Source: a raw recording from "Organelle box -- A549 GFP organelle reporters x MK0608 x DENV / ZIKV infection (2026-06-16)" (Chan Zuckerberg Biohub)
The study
Live A549 human lung adenocarcinoma cells, each well carrying one GFP organelle marker and one mCherry virus reporter, are filmed with or without dengue or Zika virus, and with MK-0608 (an inhibitor of viral genome replication) or its solvent DMSO.

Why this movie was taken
It is one of 16 fields of the Zika virus plus 30 uM MK-0608 well; companion wells are Zika with DMSO and uninfected with either treatment. Top left: GFP-G3BP1, a stress granule marker (maximum projection, which may miss part of the cells' depth). Top right: label-free phase, one plane. Bottom left: mCherry pAL17, a Zika translocation sensor; from general knowledge, such sensors are anchored in the endoplasmic reticulum and move to the nucleus once cut by the viral protease. Bottom right: merge, GFP green, mCherry magenta. Spinning-disk confocal, 0.353 µm per pixel, 4 frames at 0, 6, 12 and 18 h after the first frame; filming began a few hours after virus was added (exact time and dose not given). Gamma 0.7, fixed contrast, bright parts can saturate; no bleaching, drift or focus correction. Cells can move, divide or detach unseen between frames.

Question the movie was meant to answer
In Zika-exposed cells given MK-0608, do the distributions of G3BP1 and the virus sensor change over 18 h, and in which cells?

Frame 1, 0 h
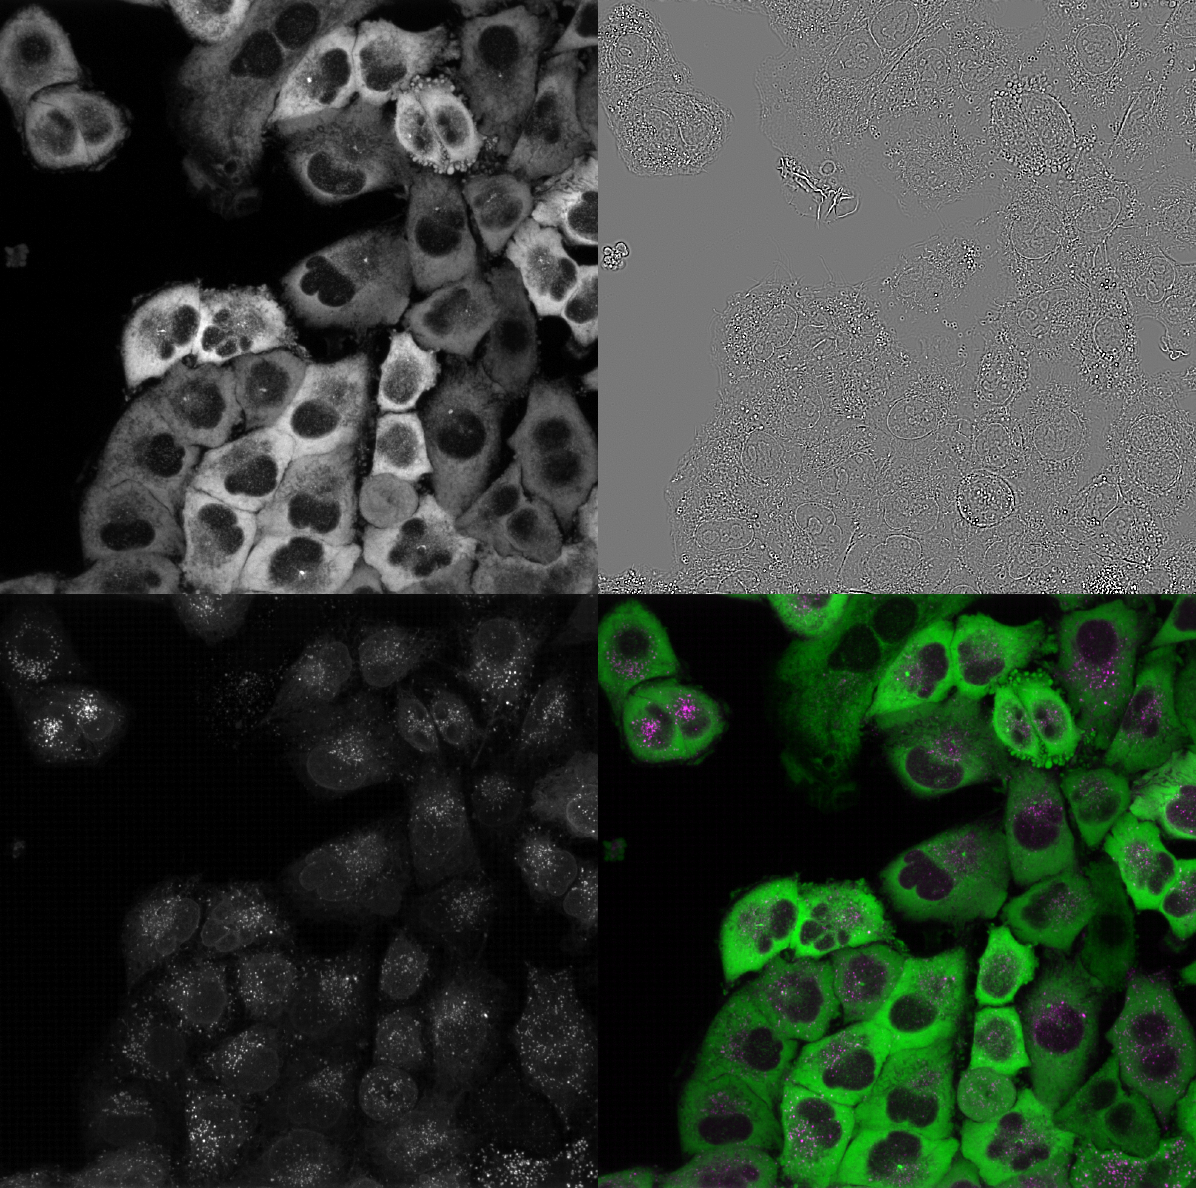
These A549 lung epithelial cells carry two reporters for different steps of infection. G3BP1 is an RNA-binding protein that normally stays dispersed in the cytoplasm; when translation stalls and mRNAs leave ribosomes, it condenses with them into stress granules. The Zika sensor is thought to sit on the ER until the viral NS2B-NS3 protease releases its mCherry to the nucleus. MK-0608, a nucleoside analogue, blocks genome copying by the viral polymerase: incoming RNA could still be translated, but probably yields too little protease to cut much sensor. The test is whether nuclei stay sensor-poor and G3BP1 stays dispersed.

At present the cells look largely unstressed by this measure. G3BP1 fills the cytoplasm and spares the nuclei, with differing expression between cells; some carry one or a few small foci, as uninfected cells of this line also do, too sparse to call a stress granule response. Most of the sensor is spread as a faint haze that outlines nuclei with a thin rim, as expected for uncut protein on the ER and nuclear envelope. Perinuclear puncta, perhaps mCherry held in lysosomes, stand out but hold a minority of the signal. The weak signal over nuclei is no stronger than in uninfected wells, so cleavage is not established. Several cells already have lobed or multiple nuclei, one close pair is blebbing, and a rounded cell with G3BP1 throughout is probably in mitosis. Infection itself cannot be read here.

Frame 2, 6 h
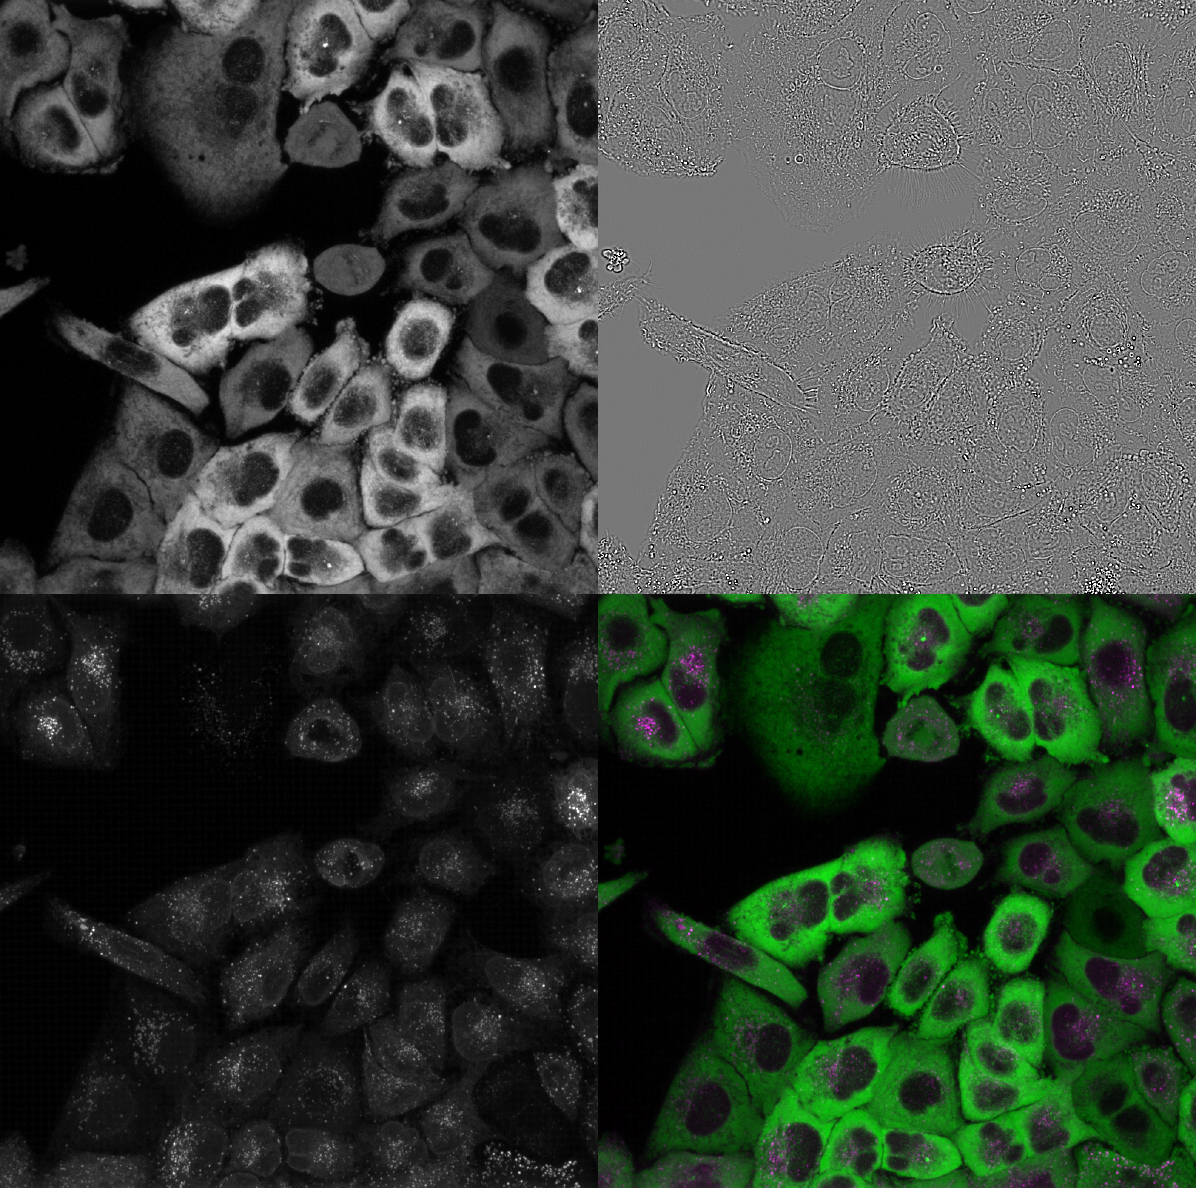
The culture keeps cycling and spreading, with no clear virus readout. G3BP1 stays dispersed in interphase cytoplasm, and only isolated foci persist in a few cells, so there is no sign of a widespread translation arrest. The sensor keeps its ER pattern, a haze with rims around nuclei plus perinuclear puncta, and its nuclear level relative to cytoplasm matches uninfected cells. That fits MK-0608 keeping protease low, but also cells that were never infected or a slow reporter; even in a Zika field without the drug, only a few nuclei have filled by this time.

Two cells beside the gap have rounded up on retraction fibres and are probably in mitosis: G3BP1 now pervades them except for a dim central band, likely chromosomes, while the sensor is largely kept out of the middle, as expected for membranes excluded from the spindle. By position, they may be the lobed-nucleus cells seen there earlier. The blebbing pair, if correctly matched, has flattened and spread, which favours recovery, perhaps after division, over death. A large, dim, multinucleate cell has extended into the open space, and an elongated cell now lies along the colony edge.

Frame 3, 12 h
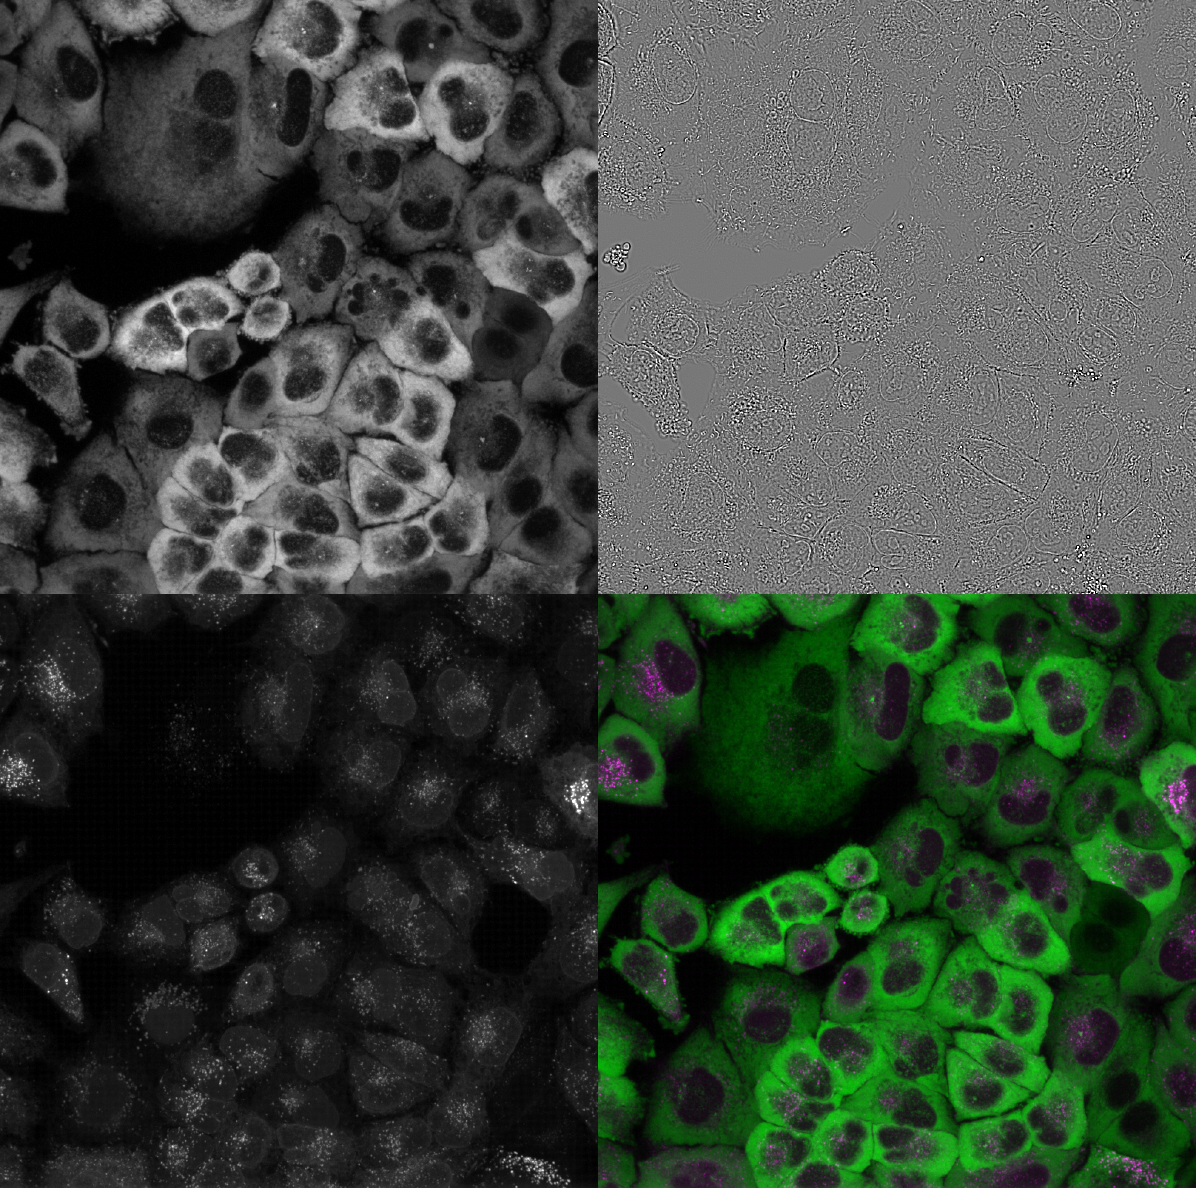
The colony is still dividing and closing its gap, while G3BP1 stays dispersed in the cytoplasm. Single foci persist in a few cells, so there is still no sign of widespread translation arrest. In most cells the sensor still lies on the ER, rimming the nuclei. In a few it has begun to move: roughly a tenth of readable nuclei now carry smooth signal at about twice the surrounding cytoplasm and have lost the rim. A large cell with one round nucleus is the clearest case. This is probably the first cleavage, since uninfected fields, with or without MK-0608, show almost no such nuclei. The drug seems to hold it back: in a Zika field given only DMSO, most nuclei have already filled and many cells carry G3BP1 granules.

The two mitotic cells are no longer round. Spread cells with lobed or multiple nuclei now occupy those places, one with a cluster of small nuclei. If these are the same cells or their daughters, mitosis probably ended with poor chromosome segregation or failed cytokinesis; uninfected wells show such nuclei too, so virus is not needed to explain them. A small, rounded pair beside the bright cells has G3BP1-poor nuclei and probably divided recently. Two shorter cells now sit near where the elongated edge cell lay, but division there was not seen.

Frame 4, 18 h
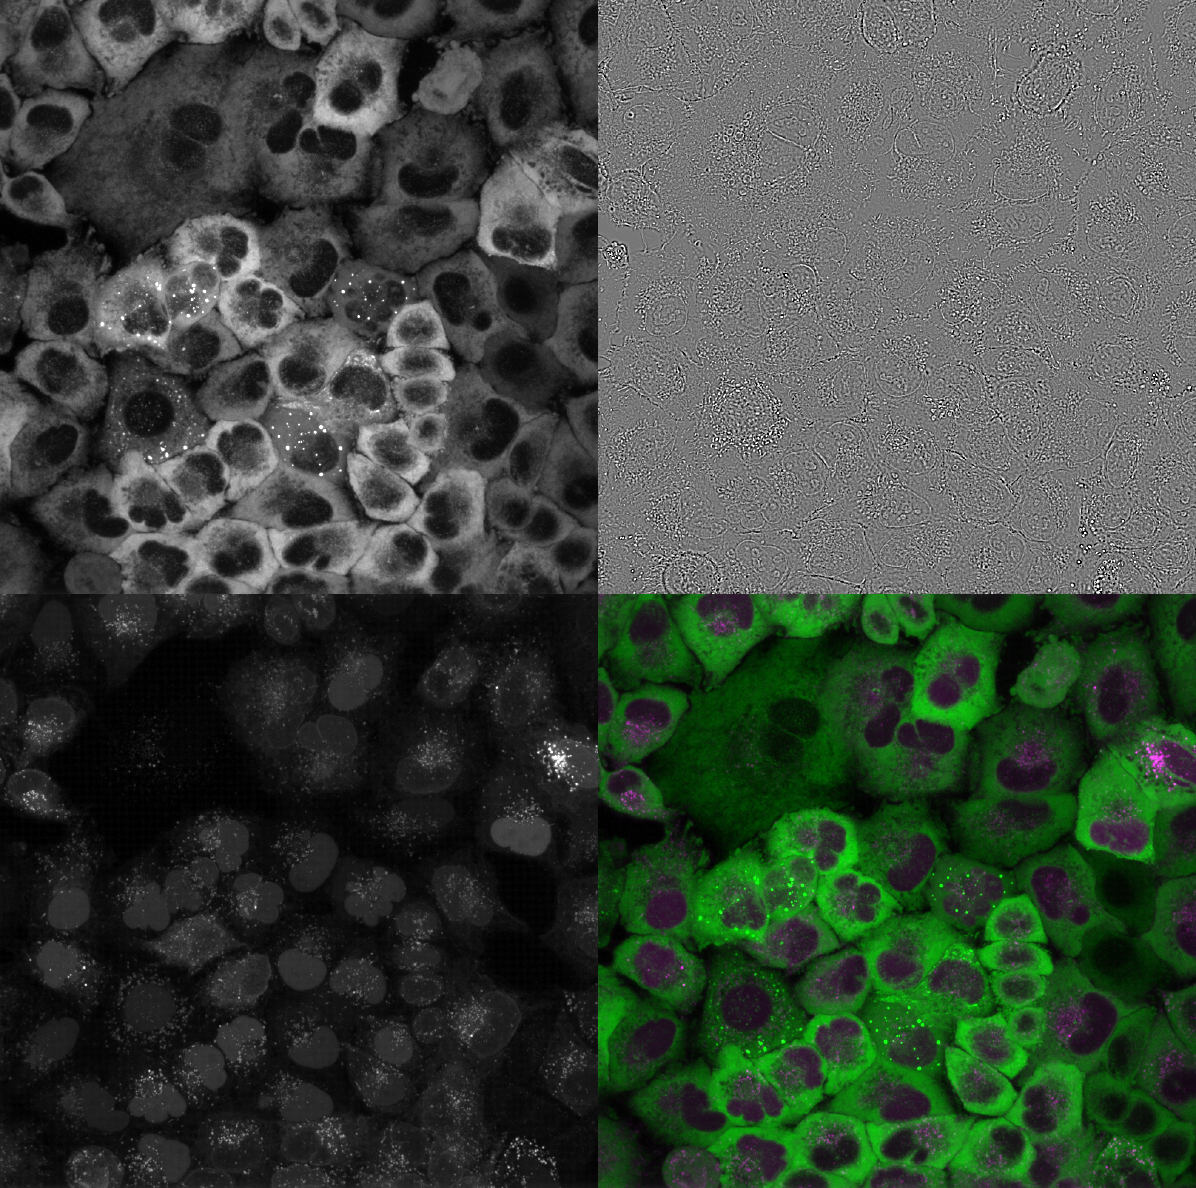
Zika protease is now probably active in many cells despite MK-0608. The sensor has filled about two thirds of readable nuclei, smooth and at least twice as bright as the surrounding cytoplasm, while the ER haze and nuclear rims have faded there. Uninfected fields, with or without MK-0608, almost never show this, so a general leak or a drug effect is unlikely. The strongest nucleus is a lobed one in a granule-free cell. The field now resembles, at lower nuclear level, what a Zika field without drug showed six hours earlier, which suggests delay and weakening rather than a full block.

A subset has also condensed G3BP1 into stress granules: about six cells in the central colony, some beside the closed gap, including a multinucleate one where the cluster of small nuclei lay. All six have sensor-filled nuclei, at ordinary rather than top levels, so granules mark a minority of the sensor-positive cells. By position, two of them had begun filling before granules appeared. Uninfected fields have no such cells, so infection is the likely trigger. In Zika-infected A549 cells elsewhere, PKR phosphorylates eIF2α after 12 h, yet bulk translation was not arrested [PMC10653888]; stalled initiation here is therefore inferred. Zika can also suppress granules [PMC6613768], which may explain why most sensor-positive cells lack them.

The colony has largely filled the gap. Two pale, rounded cells with G3BP1 throughout are probably mitotic, though one could be dying.

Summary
G3BP1 is dispersed while mRNAs are being read and condenses into stress granules when initiation stalls. The sensor is thought to sit on the ER until Zika protease frees its mCherry to enter the nucleus. MK-0608 should limit this indirectly, by stopping genome copying and so keeping protease scarce. At 0 and 6 h, G3BP1 was dispersed apart from isolated foci, and the sensor lay in an ER-like haze rimming the nuclei, with brighter perinuclear puncta. At 12 h a few nuclei had begun to fill with sensor, while G3BP1 was still dispersed. By 18 h sensor filled about two thirds of readable nuclei, and about six of these cells, in the central colony, held many G3BP1 granules. Meanwhile the colony kept growing, covering about 71% of the field at 0 h and 93% at 18 h; two cells were in probable mitosis at 6 h, and a small pair at 12 h had probably just divided. Many cells had lobed or multiple nuclei throughout, and there was no widespread death.

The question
Yes, both distributions changed, mainly between 12 and 18 h. Nuclear sensor rose in many cells, from about a tenth of readable nuclei at 12 h to two thirds at 18 h, most strongly in a granule-free cell with lobed nuclei. G3BP1 condensed in only about six central cells, all of them sensor-positive; most cells kept it dispersed. Neither change appeared in three uninfected fields, one with DMSO and two with MK-0608, so Zika infection, rather than leak or drug, is the likely cause. One Zika field with DMSO had most nuclei filled and many granule cells already at 12 h; a second MK-0608 field lagged as this one did. MK-0608 therefore probably delays and weakens the response without abolishing it. One or two fields per well cannot give the size of that effect, and nothing here reports eIF2α or translation directly.

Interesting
1. Granules occur only in cells with nuclear sensor, yet most such cells lack them, and by position two cells filled before granules appeared. This fits protease activity first and a stress response later in some cells; in other work Zika activates PKR late in A549 cells [PMC10653888] and suppresses granules [PMC6613768]. The nesting is fairly clear, the order less so. Test: image every 15–30 minutes, then stain the same cells for double-stranded RNA, NS3 and phosphorylated eIF2α, with PKR knockout.

2. The granule cells lie close together in the central colony, and two neighbours sit where a bright adjoining pair had stayed throughout. This could be local viral spread, inheritance by sister cells, or chance; with six cells in one field, confidence is low. Test: spatial statistics across all 16 fields, and lineage tracking.

3. Lobed and multiple nuclei are common from the first frame, and multinucleate cells occupy the places of the 6 h mitotic cells at 12 h. Failed segregation or cytokinesis is plausible, but the link was not tracked. Uninfected cells with DMSO or MK-0608 show the same nuclei from the start, which points to a line or reporter trait rather than virus or drug. Test: a live chromatin marker, and nuclear scoring against the parental line.

